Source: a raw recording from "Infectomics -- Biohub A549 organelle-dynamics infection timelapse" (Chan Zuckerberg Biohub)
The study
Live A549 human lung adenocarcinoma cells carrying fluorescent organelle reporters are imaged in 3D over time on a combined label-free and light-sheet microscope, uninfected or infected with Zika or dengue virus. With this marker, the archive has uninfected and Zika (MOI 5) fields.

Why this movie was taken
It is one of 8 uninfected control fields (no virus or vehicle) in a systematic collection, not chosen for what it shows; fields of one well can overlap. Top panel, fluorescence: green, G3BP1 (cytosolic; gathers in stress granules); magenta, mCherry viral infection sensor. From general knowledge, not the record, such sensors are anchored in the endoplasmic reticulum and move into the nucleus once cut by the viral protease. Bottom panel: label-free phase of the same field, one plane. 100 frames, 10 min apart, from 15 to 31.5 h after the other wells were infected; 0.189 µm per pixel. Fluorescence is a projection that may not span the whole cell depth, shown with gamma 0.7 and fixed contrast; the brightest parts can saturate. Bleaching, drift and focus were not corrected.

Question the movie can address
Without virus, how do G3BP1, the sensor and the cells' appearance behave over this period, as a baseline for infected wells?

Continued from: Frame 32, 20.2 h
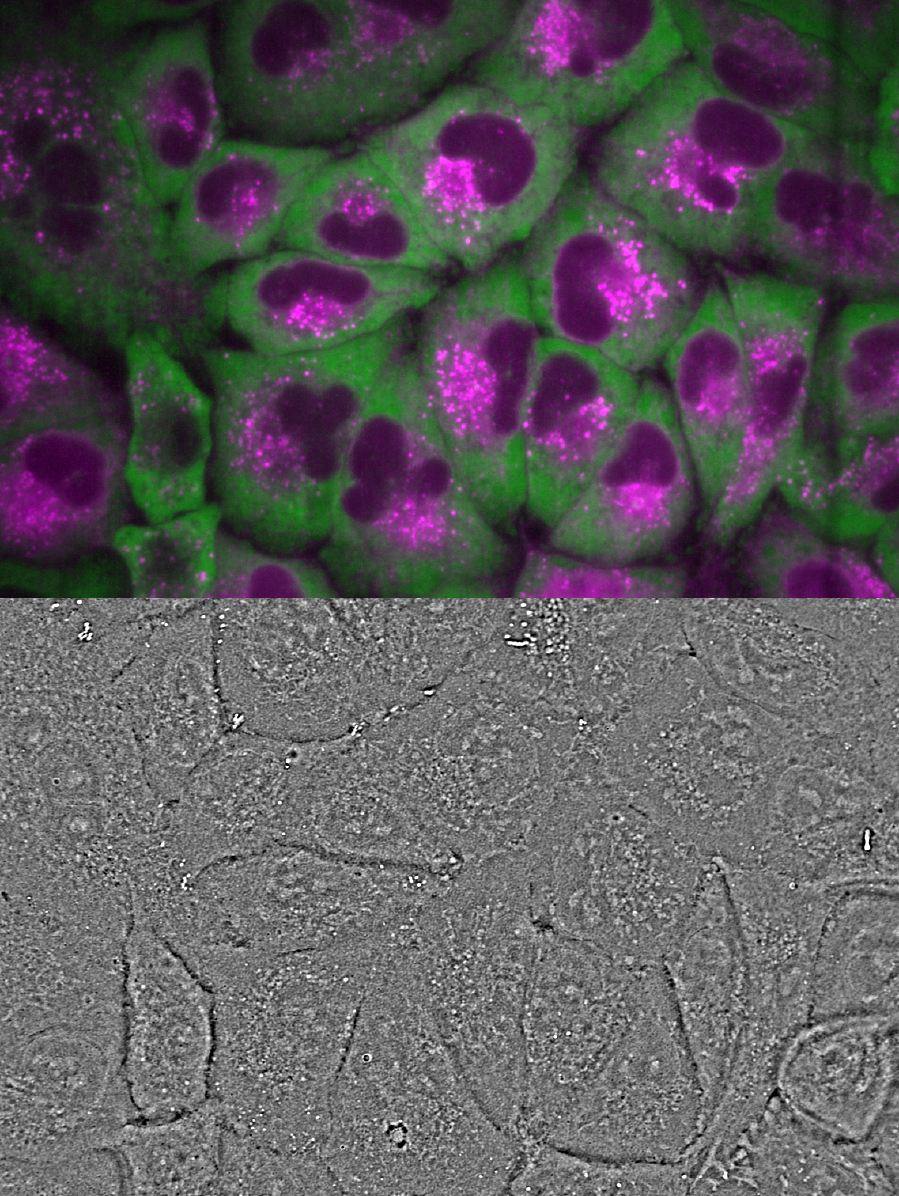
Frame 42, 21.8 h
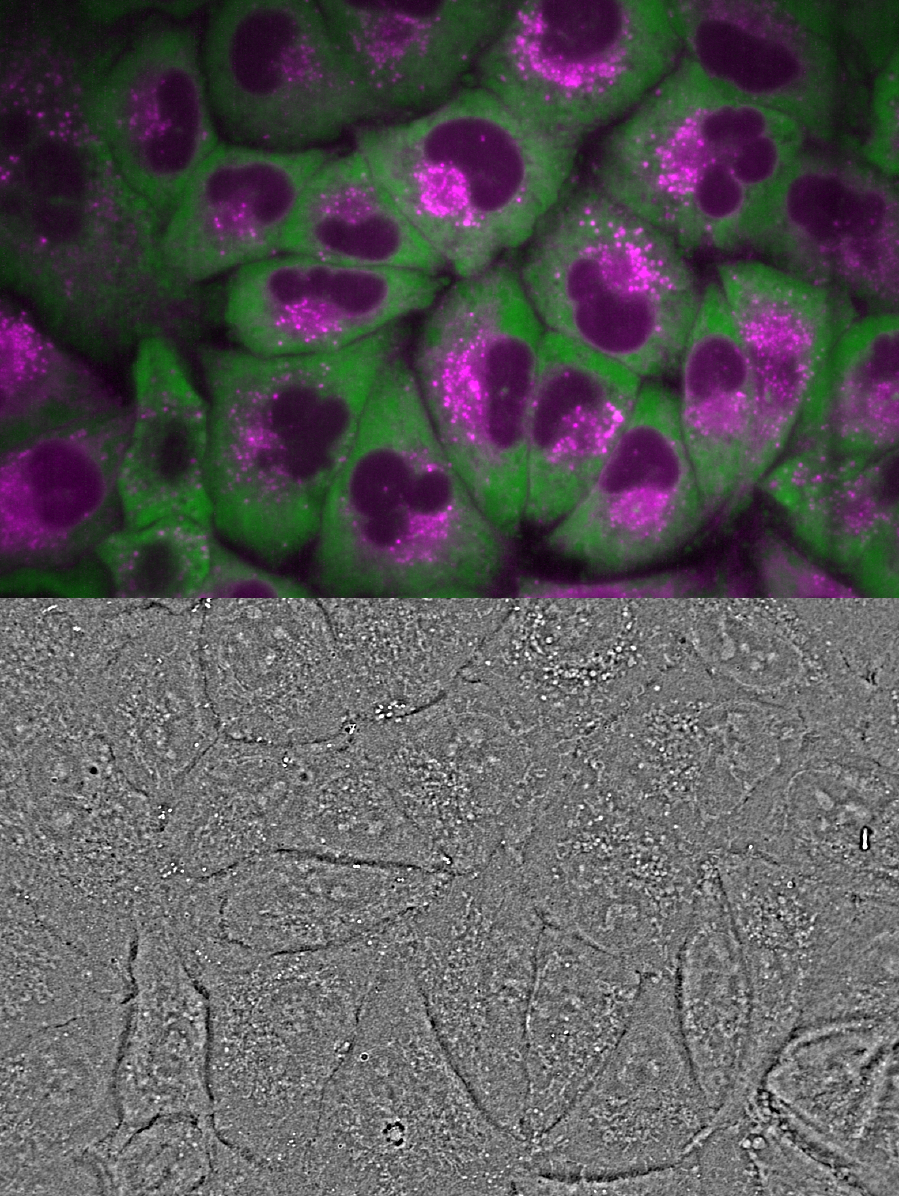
The sheet is between divisions: no cell visibly rounds up or splits in these 100 minutes, and most change is internal. In the cell just right of centre, the bilobed nucleus and its sensor cluster turn together, the cluster swinging from beside the nucleus to above it while the cell border barely moves. Such coupled turning favours nuclear rotation, probably driven by dynein and microtubules, over lobe reshaping alone. Its upper-right neighbour looks different: its nucleus goes from two lobes to three or more as the puncta gather on one side, so deformation may contribute there.

In the top cell, the puncta spread from one flank into a crescent around the nucleus, and refractile granules in phase take up the same crescent. This supports real vesicles, probably lysosome-related, over ER patches. On the right, the slender cell beside the upper daughter of the 15.2 h division draws in its long lower tail, and its puncta, which had extended into the tail, collect above the nucleus, as in a cell that is re-polarising or releasing its rear attachment.

G3BP1 stays diffuse and nuclear sensor remains faint, so this reorganization alone triggers neither readout.

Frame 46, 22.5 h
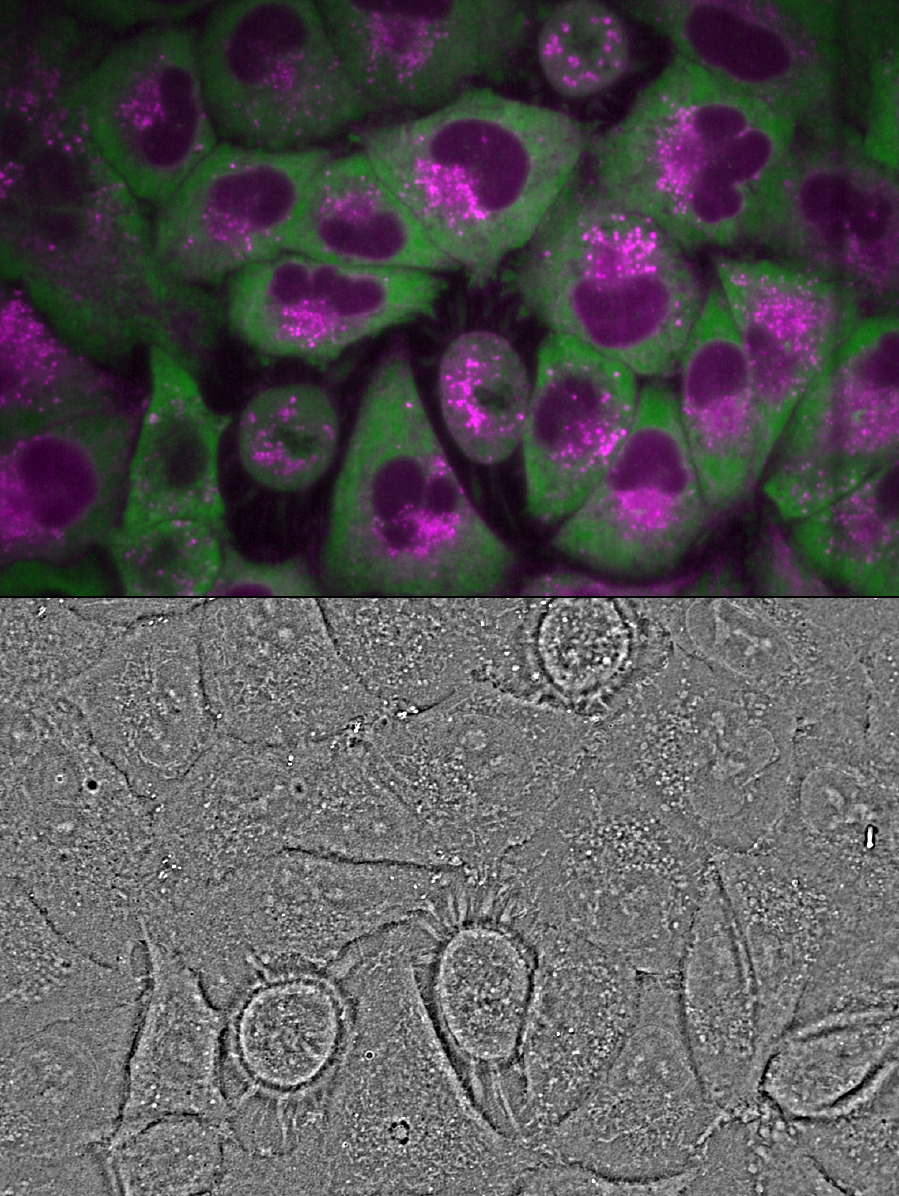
Three cells enter mitosis almost together, ending the lull, though nothing here shows that they are coordinated. In the central cell, the nucleus is intact at 22.2 h. By 22.3 h its outline is breaking up and the sensor spreads into its space while the cell is still elongated. By 22.5 h the cell is oval, with spiky retraction fibres. Envelope breakdown therefore begins before most of the rounding, which probably follows as adhesions loosen and cortical actomyosin tension rises.

The multilobed cell to its lower left loses its lobed outline by 22.2 h and rounds by 22.3 h, so an irregular nucleus does not prevent mitotic entry. Irregular dark patches among the puncta in both cells are probably condensed chromosomes. The top cell also rounds by 22.3 h; its earlier vesicle crescent may have been late-G2 reorganization.

The bilobed nucleus beside the central cell smooths into a kidney shape, so reshaping may accompany the rotation I favoured. G3BP1 shows no clear granules.

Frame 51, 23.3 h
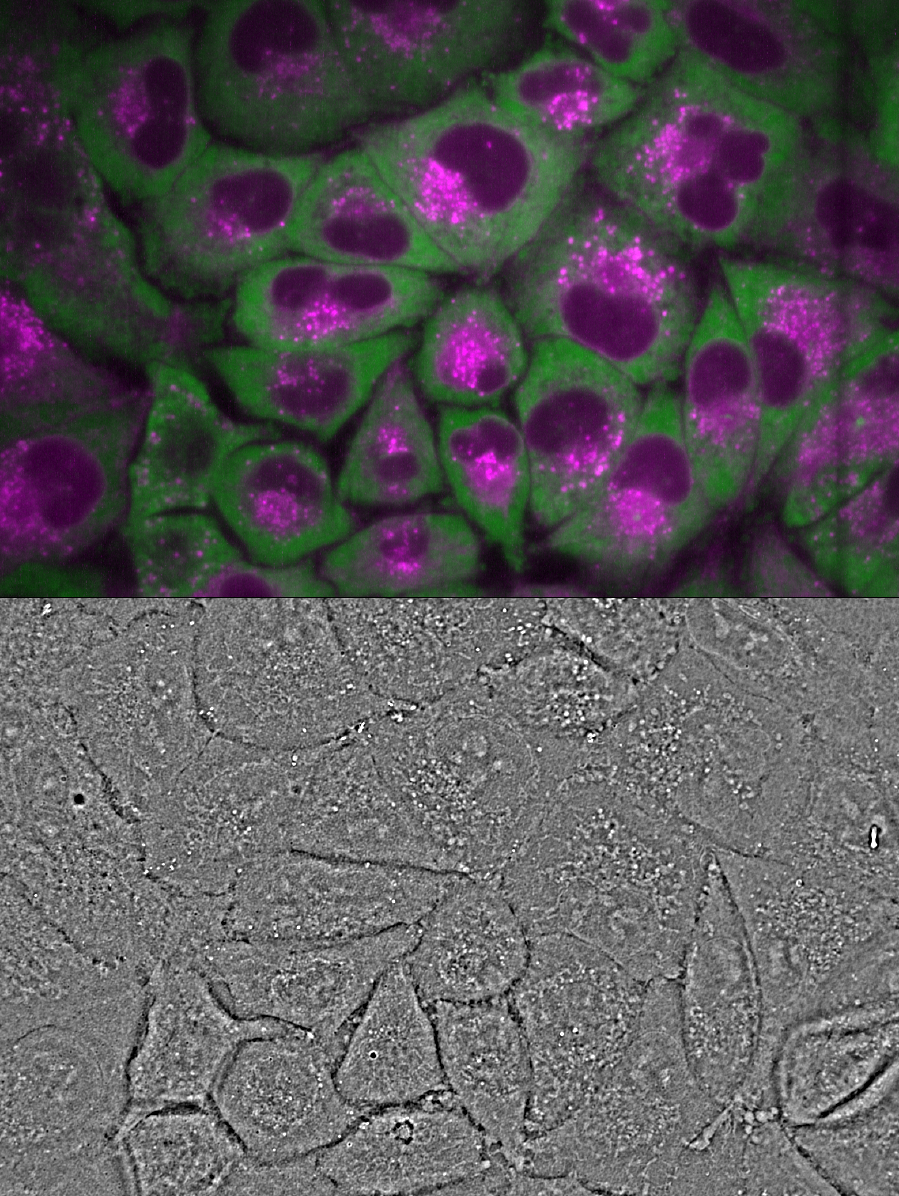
Four cells complete mitosis here. The two rounded cells near the centre and the one at the top split by 22.7–23.0 h. The triangular cell between the lower two still has a lobed nucleus at 22.5 h, loses its outline by 22.7 h, rounds by 22.8 h and is splitting by 23.2 h. In the three lower cells, breakdown to furrowing takes about 30 minutes, suggesting the spindle checkpoint is satisfied promptly, even in cells that began with lobed nuclei.

During furrowing, sensor puncta stay toward the ends while G3BP1 fills the space between, so both daughters inherit vesicles. Re-spreading is fast: the last pair is angular within ten minutes, probably guided by retraction fibres. The central mother's lower daughter re-forms a nucleus that is two-lobed by 23.3 h, so lobing can arise soon after mitosis. Its sister's nucleus looks smaller, but puncta may cover it.

The G3BP1 signal falls by roughly half as the central cell rounds and recovers in the daughters, too fast to be explained by destruction and resynthesis. Dilution into the former nuclear space and a projection that misses part of the tall cell could each contribute. No stress granules form; the one clear G3BP1 focus is a single small spot within the vesicle cloud of a cell at the right.

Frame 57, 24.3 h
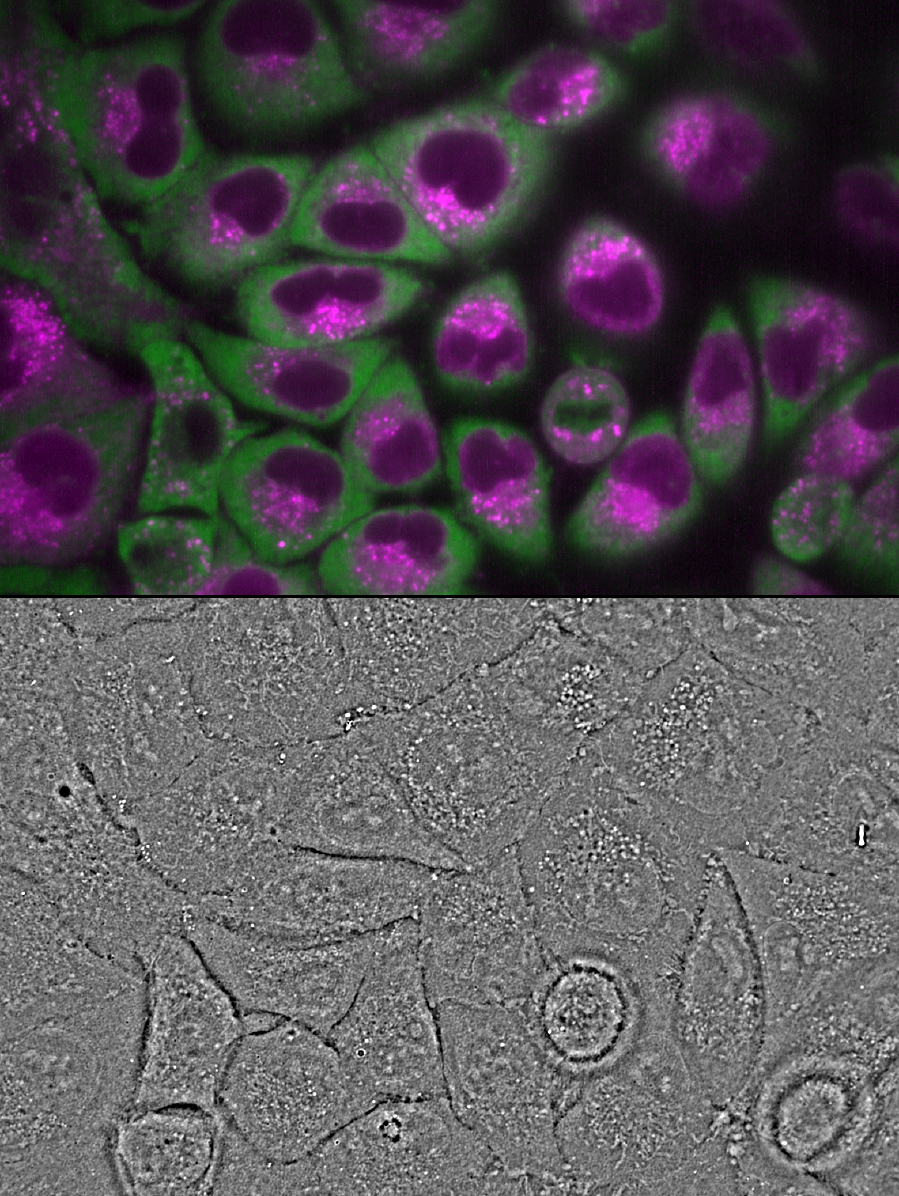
Another interphase cell, right of centre, enters mitosis and builds what looks like a metaphase plate. Its nucleus is still outlined at 23.8 h. By 24.0 h the outline is blurred and the cell is drawing in, and by 24.2 h it is round. Its puncta, first gathered on one side, are now split into two groups flanking a dark bar that is sharp at 24.3 h. The bar is probably aligned chromosomes, with vesicles collected toward both spindle poles. At the lower right, an elongated cell also becomes round with scattered puncta and no visible nucleus, probably entering mitosis, though death is possible.

The newborn cells expand their nuclei. The central mother's upper daughter reveals several lobes as its puncta move aside, so the small nucleus I described was largely hidden.

The abrupt loss of G3BP1 around right-hand cells at 24.3 h is a focal shift, since phase shows them still spread. Where G3BP1 remains visible, it forms no clear granules.

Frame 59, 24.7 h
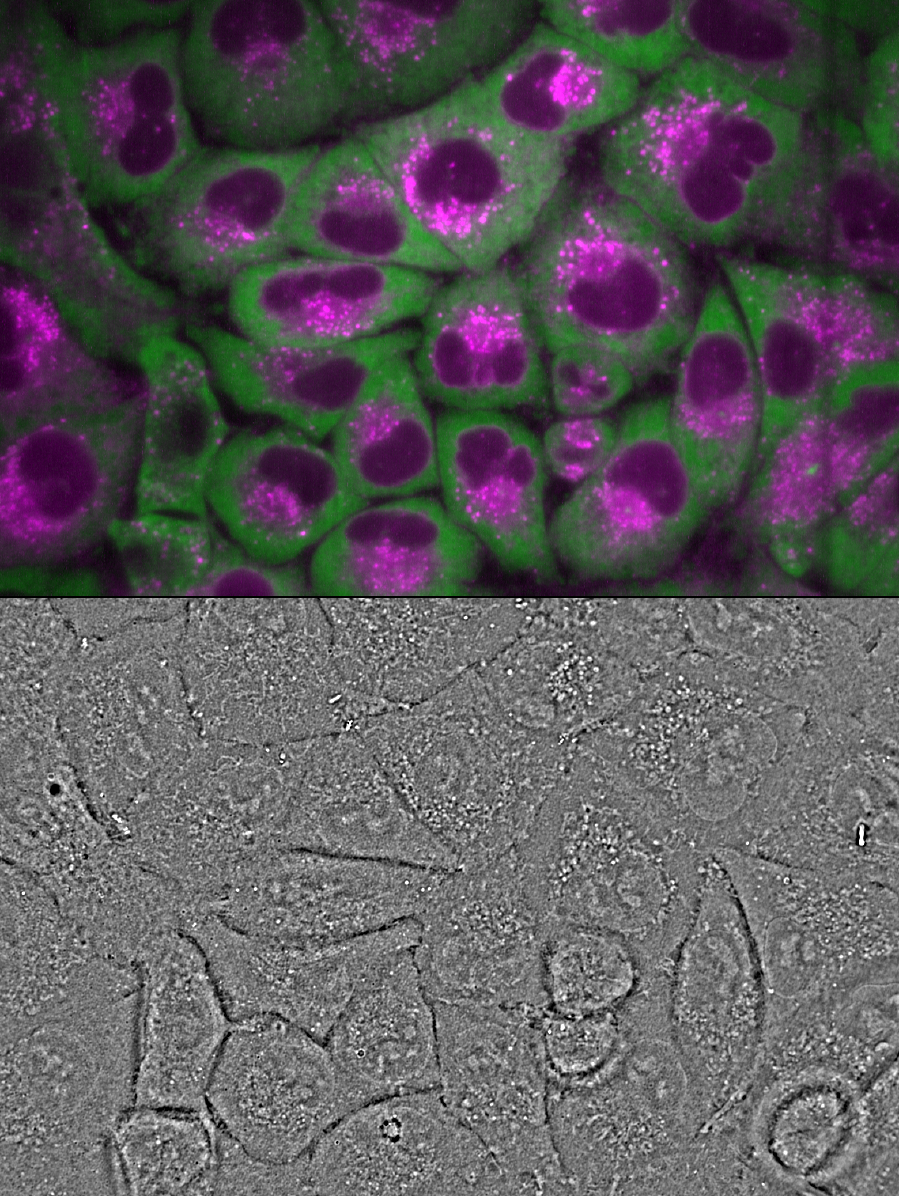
The cell with the dark bar divides along the axis its vesicle clusters predicted, supporting the metaphase-plate reading. The bar is sharp at 24.3 h. By 24.5 h the cell has stretched perpendicular to it and pinched at the waist, with lumpy, bleb-like edges in phase, as expected from cortical actomyosin tension. By 24.7 h two compact daughters have smoother edges, and each carries puncta. The upper one already has small, irregular dark nuclear areas, probably chromosomes decondensing as the envelope re-forms; the lower has a dark band between puncta and seems slightly less advanced. Plate to separate daughters thus takes about 20 minutes.

The round cell at the lower right remains round in phase without dividing, so delayed mitosis or death remains open.

G3BP1 reappears smoothly around the right-hand nuclei as focus returns, confirming it was never lost. At least three interphase cells on the right each hold one small G3BP1 focus, 1–2 µm across, at the heart of the vesicle cloud. One focus per cell, placed where vesicles converge, suggests a centrosome-associated pool rather than stress granules, though no centrosome marker is present to test it.

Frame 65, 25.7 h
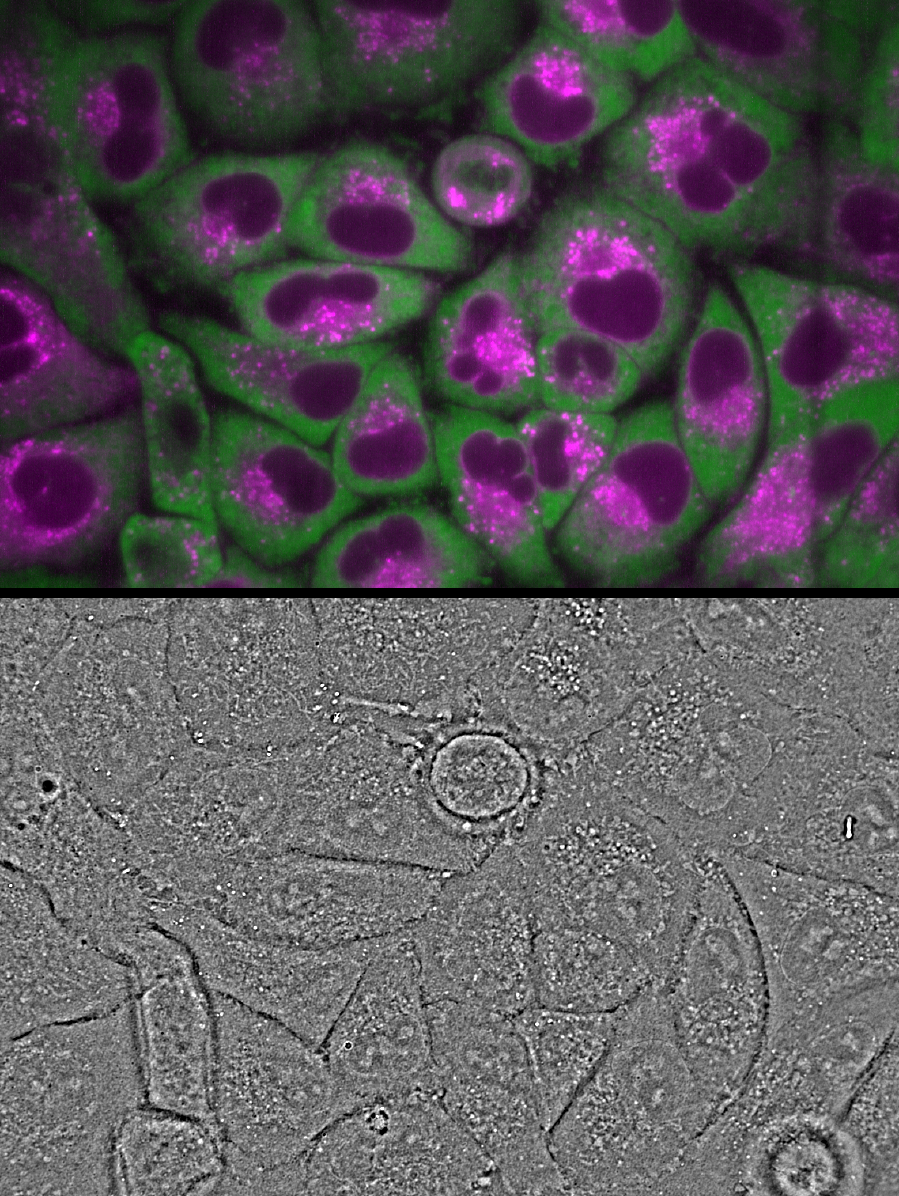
Another cell above the centre enters mitosis, with a slow preparation and a fast switch. Its nucleus stays outlined through 25.0 h; by 25.2 h sensor invades the nuclear space, leaving dark patches among puncta while the cell is still spread. Ten minutes later it is round, ringed by retraction fibres. At 25.7 h it has not divided: a dark central zone enclosing some G3BP1 signal could be a ring of chromosomes or a tilted plate, and most puncta lie at one side.

The newborn pair flattens by about 25.2 h. The lower daughter, which I judged less advanced, soon has the larger nucleus, and both nuclei are lobed or indented by 25.7 h. In their upper-left neighbour, the lobed nucleus and puncta swing together by roughly a quarter turn, again favouring nuclear rotation.

The lower-right cell stays round for over 80 minutes, far longer than the mitoses timed here, and its fluorescent profile shrinks while phase still shows a full round body. It is probably lifting above the imaged depth, so arrest, detachment or death becomes more likely. The single G3BP1 foci persist in the same cells and stay small. Stress granules would be expected to be several per cell and to come and go with stress, so these steady single foci do not count as a stress response.

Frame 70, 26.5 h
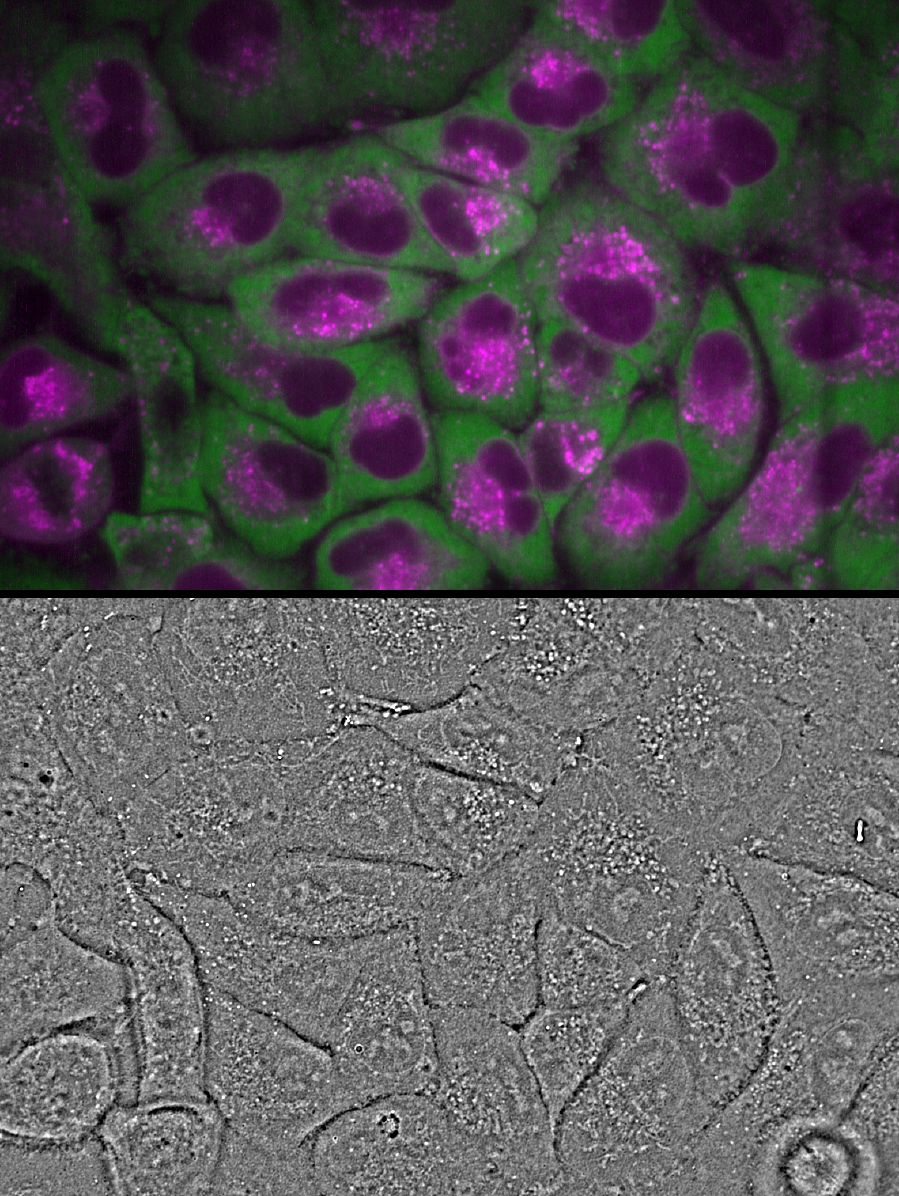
The round cell above centre completes mitosis, supporting a tilted-plate or ring view of its chromosomes. By 25.8 h it has two irregular daughters with lobed, blebbing edges, roughly 40 minutes after its nuclear boundary was lost. By 26.0 h both daughters have spread, and their nuclei exclude G3BP1. Their sensor puncta now lie largely on the sides facing each other, perhaps because centrosomes shift toward the midbody late in division. The nuclei then enlarge, while the lower daughter's puncta settle to one flank.

Two large cells at the lower left follow. The upper one, cut by the edge of the field, has a spread body and a large lobed nucleus at 25.7 h, has retracted and rounded by 25.8 h, and at 26.0 h shows no nucleus, only puncta packed into a short bar. By 26.2 h it is re-spreading with a small new nucleus beside the puncta, which enlarges by 26.5 h. It has probably divided, with its sister out of view. The lower one keeps its nuclear outline through 26.2 h, loses it by 26.3 h and rounds by 26.5 h, with puncta around an irregular dark centre that probably holds chromosomes.

The lower-right round cell persists in phase without dividing. G3BP1 remains diffuse apart from the small single foci, and sensor shows no sustained nuclear gain.

